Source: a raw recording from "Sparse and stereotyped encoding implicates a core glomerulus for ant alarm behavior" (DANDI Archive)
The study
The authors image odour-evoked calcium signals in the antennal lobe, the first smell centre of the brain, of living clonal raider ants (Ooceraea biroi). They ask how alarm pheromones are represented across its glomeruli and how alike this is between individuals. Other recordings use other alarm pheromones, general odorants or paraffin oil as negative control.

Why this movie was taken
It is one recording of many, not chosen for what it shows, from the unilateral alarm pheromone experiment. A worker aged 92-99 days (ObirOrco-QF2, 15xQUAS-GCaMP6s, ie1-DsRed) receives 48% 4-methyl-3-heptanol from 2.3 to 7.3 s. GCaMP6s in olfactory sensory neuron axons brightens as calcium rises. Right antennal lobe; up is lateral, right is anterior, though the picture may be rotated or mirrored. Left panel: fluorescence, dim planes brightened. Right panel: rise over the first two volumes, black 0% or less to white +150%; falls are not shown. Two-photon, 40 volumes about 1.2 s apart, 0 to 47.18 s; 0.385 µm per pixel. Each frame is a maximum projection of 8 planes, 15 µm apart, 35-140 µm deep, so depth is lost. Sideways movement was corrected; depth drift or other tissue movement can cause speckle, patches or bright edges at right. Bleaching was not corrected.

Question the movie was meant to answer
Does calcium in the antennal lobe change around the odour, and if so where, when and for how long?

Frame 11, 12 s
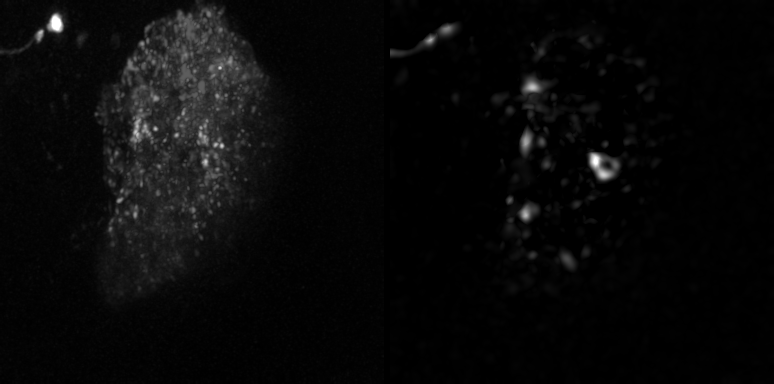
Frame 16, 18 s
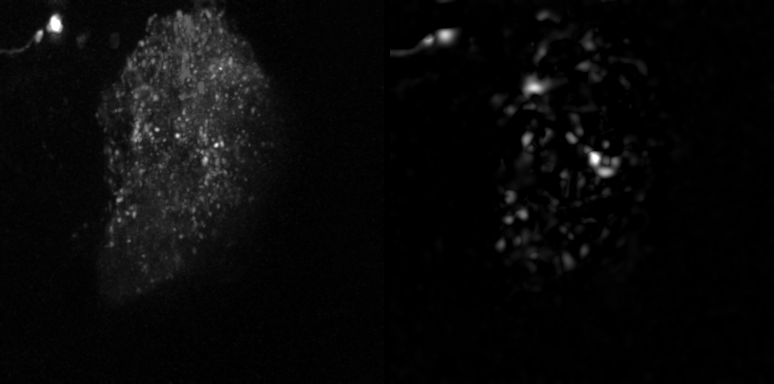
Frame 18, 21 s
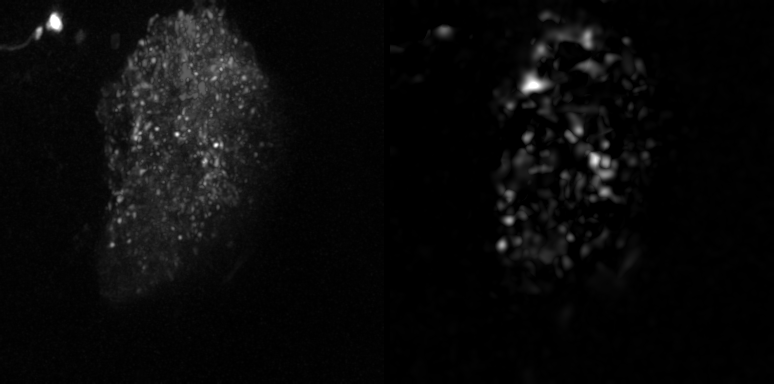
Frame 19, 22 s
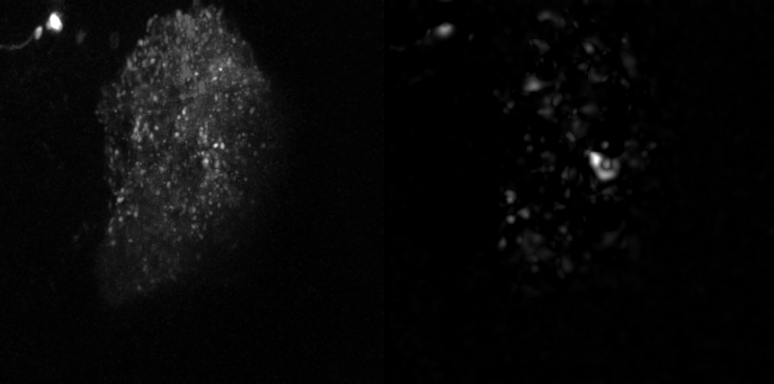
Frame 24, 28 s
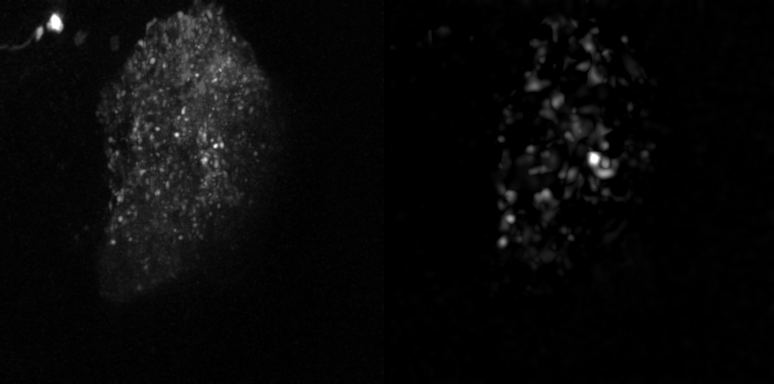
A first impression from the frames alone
One glomerulus responds late and stays raised for about 30 s after a 5 s alarm-pheromone pulse. Frames: patches at 7-8 s become a closed ring by 10 s, strongest near 14-15 s. The ring stands out in still volumes (22, 38 s) when other rises collapse, and fades by about 40 s. Earlier notes: it recurs in a second trial of this ant, and the site also responds to 4-methyl-3-heptanone. Knowledge: GCaMP6s decay alone should not last this long. Inference: sustained firing, lingering odour or store release keeps calcium high. Such a signal could outlast the odour and hold an alarm state; no behaviour was recorded.

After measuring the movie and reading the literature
Alarm scent response lags and outlasts the puff
In one living ant, a spot in the smell centre brightened about five seconds after a five-second alarm-scent puff was switched on and stayed bright for about 20 to 25 seconds in both trials, but scent at the antenna was not measured, so slow delivery or clearance may explain it as well as prolonged nerve activity.

Not testable here: whether odour was still at the antenna, whether sensory neurons were firing, whether stores released calcium, and whether paraffin oil does the same. The cause is therefore open.

Seen. In one ant, in 2 of 2 trials with the alcohol 4-methyl-3-heptanol, one ring-shaped patch of sensory axon endings brightened late and for long. In this movie it was half up at 8.7 s, stayed near a doubling to about 17 s and was back to half at about 34 s; the command ran from 2.3 to 7.3 s. The raw picture brightens there while its surround dims, and no random patch stays as bright in every volume. The ring ignores fast tissue movement, but its slow fall overlaps with slow depth drift, so its end is uncertain. The projection of only 8 planes cannot create the abrupt, repeatable onset, but could merge two glomeruli or distort the late outline.

The same patch answered the ketone in 1 of 1 trials, about 3 s sooner and for less time. A similar medial patch appears in 2 of 2 other ants given the alcohol, identity unproven and one movie poor. Among patches not dominated by speckle, this one has the latest half-fall in 4 of 4 alcohol movies, by 2.4 s at least; not in the ketone movie.

Inferred. It is probably PG_b, the broadly tuned 'panic glomerulus'. The lag depends on the chemical, a second patch in the same ant rises with the ring in both alcohol trials, and the laboratory's own analysis treats frames 1-5 as baseline after a 3 s delivery delay. Slow arrival and clearance of a concentrated odour, with higher sensitivity of this glomerulus to the falling tail, is my preferred account (about 55%). Two findings go against it. The ring outlasts its neighbours, which prolonged sensory activity (about 33%) would also give. And one patch in this movie was half up at 3.6 s, before the ring, though it was absent in the second trial. Fly work has shown sustained post-pulse activity and left the same question open. Indicator decay alone does not fit two decay constants at one site.

The Cell paper could not be opened. The nearest paper opened, PMC11265976, says in its Fig 3C caption that it plots PG_b time courses including this dataset's ants, so the response is very probably in print. What is left is the undiscussed lag between odours and the longer stay, each on few movies. Measuring odour at the antenna, beside paraffin-oil trials, would decide.

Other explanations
1. Prolonged firing or intracellular calcium after the odour has gone: about 33%. For: the ring-like site ends last in 4 of 4 heptanol movies. Fly work shows post-pulse firing at high concentration and leaves lingering odour v intracellular cascades open (PMC4994068); prolonged ORN-axon calcium also follows near-rectangular PID-checked pulses in flies (PMC5960692). Against: nothing here separates it from odour clearance plus higher sensitivity. Store release is wholly untested.
2. Slow GCaMP6s decay alone: about 3%. The same site decays with tau about 20-24 s for heptanol and 14 s for ketone; established knowledge puts the indicator's decay at seconds.
3. Drift or movement making the ring: about 4%. Against: abrupt reproducible onset, fixed place, fast fluctuations unrelated to drift. For: slow trends overlap (r = 0.74, 0.90 and 0.78 in the three same-ant movies), so drift could shape the tail.
4. Two glomeruli overlapping in the depth projection: about 15%, compatible with the above. The ring turns U-shaped late; only planes could tell.
5. A special alarm-holding property: about 5%. No behaviour was recorded, and in the ketone movie another site (143,88) stays up longer, although its fluctuations follow speckle (r = 0.69).

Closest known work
Nearest: PMC11265976 (opened): same lab, line, indicator, odours, dose and, I infer, glomerulus; plots PG_b time courses including this dataset's ants. Left as possibly new: the passages read do not discuss the alcohol-later-than-ketone onset or the longer stay of this site than its neighbours. Both rest on few movies (1 ant; 4 movies of 3 ants).
PMC4994068 (opened): intense pulses give sustained post-pulse activity in fly sensory neurons, cause unresolved. Differs: voltage imaging, and terminals are sharpened by GABA receptors where here they stay bright.
PMC5960692 (opened): on, off and prolonged calcium responses in fly ORN axons, PID-checked. Differs: 10 s pulses; most return to baseline within the 20 s recording.
PMC9941220 (opened): clonal raider ant alarm pheromone, EAG and behaviour; no glomerular imaging.
PMC12848076 (opened): honey bee alarm-pheromone receptors with time courses; other species, no match for prolonged responses.
PMC6038709 (not opened): fly sodium/calcium exchanger and sensory neuron calcium; a lead only.

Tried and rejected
- Display artefact: rejected; raw ring brightens while its surround dims.
- Repeated or spliced frames: rejected; frame-to-frame differences are steady at 2.0-3.5 grey levels.
- Movement speckle: rejected for the plateau by the random-disc null and fast-fluctuation test; not excluded for the tail.
- My first claim that other sites are equally long: narrowed. With raw-panel checks other sites also outlast the command by 10 s or more, but the ring-like site ends last in 4 of 4 heptanol movies.
- (143,87) sites in all same-ant movies: follow speckle (r = 0.60-0.71); not used.
- Early (135,213) site: raw-confirmed in the main movie but absent in trial two; kept as evidence against late odour arrival, not as proof.
- The medial site in rec_15996357: tracks the rest of the lobe (r = 0.83); weak. Fast fluctuations of the rec_16003617 sites also partly follow speckle (r = 0.44-0.57 in discs).
- 0.75% hexanol as a negative control: rejected; ant, odour and dose differ.
- Searches for odour-specific delivery dynamics gave no direct test for this rig.

